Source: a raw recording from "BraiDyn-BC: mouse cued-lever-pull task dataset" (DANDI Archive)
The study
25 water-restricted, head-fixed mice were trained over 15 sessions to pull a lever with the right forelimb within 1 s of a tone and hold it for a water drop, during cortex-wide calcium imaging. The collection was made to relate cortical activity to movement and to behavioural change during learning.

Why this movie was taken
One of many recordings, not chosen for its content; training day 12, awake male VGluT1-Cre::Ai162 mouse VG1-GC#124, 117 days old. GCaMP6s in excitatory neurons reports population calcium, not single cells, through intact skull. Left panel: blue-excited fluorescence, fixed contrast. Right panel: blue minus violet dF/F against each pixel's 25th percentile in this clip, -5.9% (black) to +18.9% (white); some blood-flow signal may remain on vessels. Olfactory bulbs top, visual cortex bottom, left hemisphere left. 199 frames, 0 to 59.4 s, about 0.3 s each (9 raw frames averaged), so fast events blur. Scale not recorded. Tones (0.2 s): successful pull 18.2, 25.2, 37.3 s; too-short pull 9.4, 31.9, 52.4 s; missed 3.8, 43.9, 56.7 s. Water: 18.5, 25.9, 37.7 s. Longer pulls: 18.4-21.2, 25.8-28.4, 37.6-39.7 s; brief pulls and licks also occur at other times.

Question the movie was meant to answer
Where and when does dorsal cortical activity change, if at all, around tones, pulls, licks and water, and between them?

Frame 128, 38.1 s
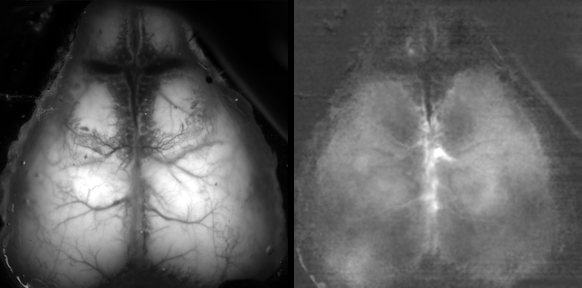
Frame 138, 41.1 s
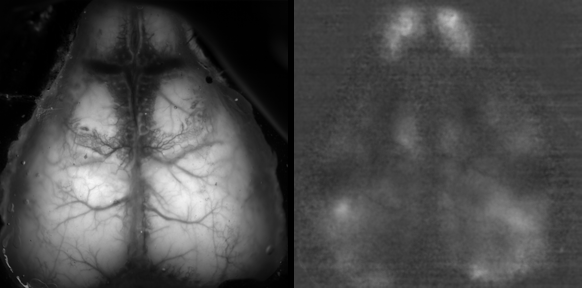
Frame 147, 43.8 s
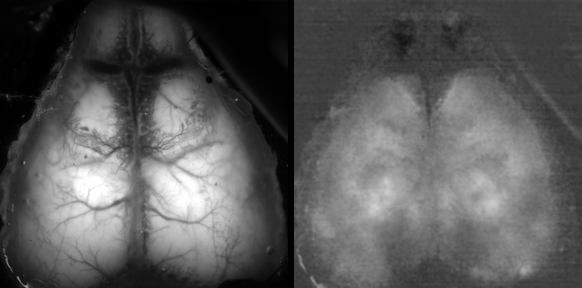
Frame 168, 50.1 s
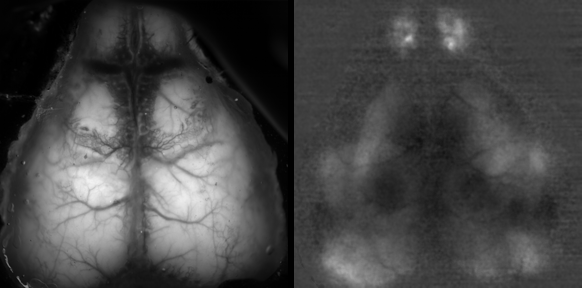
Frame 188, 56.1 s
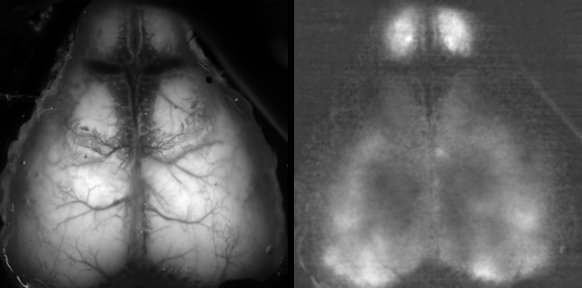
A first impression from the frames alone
The two olfactory bulbs uncouple: the left drops for about 2 s while the right stays strong. The bulbs rise and fall together in almost every earlier frame, including 45.6 s, yet at 47.4 s the right bulb is far more active than the left; the notes place the left low from 46.8 to 48.9 s apart from a partial return at 47.4 s. A common sniff rate should affect both sides. One-sided nostril blockage, a lateralised odour or side-specific feedback inhibition are possible. It is too fast for a nasal cycle if mice resemble humans, in whom it takes hours. The earlier summary also reports a left dropout in a resting session of this mouse, which would argue against a task cause.

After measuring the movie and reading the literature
Left smell centre briefly dims while right brightens
In one awake mouse the two olfactory bulbs, which normally brighten and dim together, split for about two seconds, the left dimming while the right brightened, and a similar split was found in one of five other recordings, from the same mouse at rest 15 days earlier; the cause is untested.

What cannot be tested here comes first. There is no nostril airflow, respiration, raw violet movie or nose video, so the cause of this event stays open. The count is small: two events in six clips, both in one mouse (2 of its 3 clips), none in three other mice.

The observation itself holds. For 45 s the two bulbs correlate at 0.98. Between 46.2 and 46.8 s the left falls from 8.0 to 2.4 % and the right climbs from 9.1 to 12.0 %; the left partly returns at 47.4 s and the two rejoin by about 49.2 s. Seven frames lie beyond 5.5 robust SD and no others pass 4.5. The right therefore rises, which the first reader did not say. The rest clip, 15 days earlier, shows a larger split of the same direction for about 2 s, 18 SD, then one frame of the reverse.

Could the processing have made it? The nine-frame averaging can blur timing but would not oppose the two sides. Baseline choice and violet subtraction do not create it, as the blue channel alone shows both events, more weakly in the main clip (peak -7.3 SD, four frames). In that channel one day-11 frame reaches +4.6 SD. The bulbs do not move and the inferred violet change is near zero in the main clip, but it is -1.4 % on the left at rest. Excerpting limits the rate: each session contributes only 60 s.

A focal, glomerulus-like pattern accompanies both events and matches across sessions (r 0.57 left, 0.84 right, both above the shifted or flipped nulls, the left only just). I first thought it began with the split. The added tests went against that. It exceeds half strength in 58 main and 46 rest frames, of which only 7 and 6 are uncoupled, and before the events it is stronger around licks. It is a recurring, largely lick-linked pattern and not a sufficient cause.

In the main event the left hot spot survives while its surround falls, so full nostril blockage does not fit; in the rest event the hot spot falls too. The two events may thus differ. A brief shift of airflow to the right nostril is my preferred inference (about 45 %), with inhibition next (about 30 %). The first reader's candidates are untested, but occurrence at rest argues against a task cause, and the timing excludes a nasal cycle.

The passages read of the source paper report bulb activity following the pupil but nothing on left-right differences. The nearest opened paper, PMC11540595, drives the bulbs separately by stimulating one nostril. What remains new is only that a similar split arose spontaneously, twice, in one mouse.

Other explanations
1. Inhibition within or between bulbs, odour-driven or not (about 30 %). For: in main the diffuse left signal falls while the focus persists. Against: at rest the left focus falls too; the same map usually occurs without uncoupling (51 of 58 and 40 of 46 map frames).
2. Lateralised odour or fluid source alone (about 10 %). For: right hot spot brighter, map lick-related. Against: the left change is mainly loss of diffuse activity.
3. Central state or feedback change (about 10 %). For: cortex becomes widely active from about 44 s in main. Against: event maps of cortex differ between the two events and none shows a matching one-sided loss.
4. Optical, blood-flow, motion or processing artefact (about 5 %). Against: visible in blue alone in both events, no movement. For: inferred violet fall of 1.4 % on the left at rest; fewer significant frames in blue alone.
5. Nasal cycle: too fast (established knowledge).

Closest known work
Nearest opened: PMC11540595 (passages). Awake mice, odours delivered to one nostril; glomerular responses follow the stimulated side, and after naris occlusion odour to the open side dominates. Same: bulbs can be driven separately through their nostrils. New here: a spontaneous, reversible split lasting about 2 s, in 2 of 3 clips of one mouse.
PMC3610170 (opened, passages): awake bulb imaging, global sniff-linked fluctuations plus focal odour hot spots; no left-right split in the passages.
PMC3027679 (opened, abstract and introduction): nasal flow rate reshapes bulb activity, spontaneous included; anaesthetised rat, imposed flow.
PMC3166066 (opened, passages): source of spontaneous bulb activity; cites naris closure attenuating mitral/tufted firing (Philpot 1997, not opened).
PMC7193154 (opened, passages): c-Fos asymmetry after repeated odour, via AONpE; fixed tissue.
PMC13339859 (opened, passages): single sniffs of food held under the nares; no bulb asymmetry in the passages.
PMC7192517 (abstract only): zebrafish interbulb connections.

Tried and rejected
Motion, duplicates, saturation and ROI choice do not explain it. Complete silencing or blockage of the left in main: rejected by the surviving hot spot. My own earlier claim that a new odour-like map starts with the split: rejected, since the map recurs earlier, mostly with licks, and usually without a split. A common cortical correlate: not found. Spatial texture SD: uninformative because it scales with brightness. The within-clip map match is partly built in, as its template comes from the same clip; the cross-session test is independent.

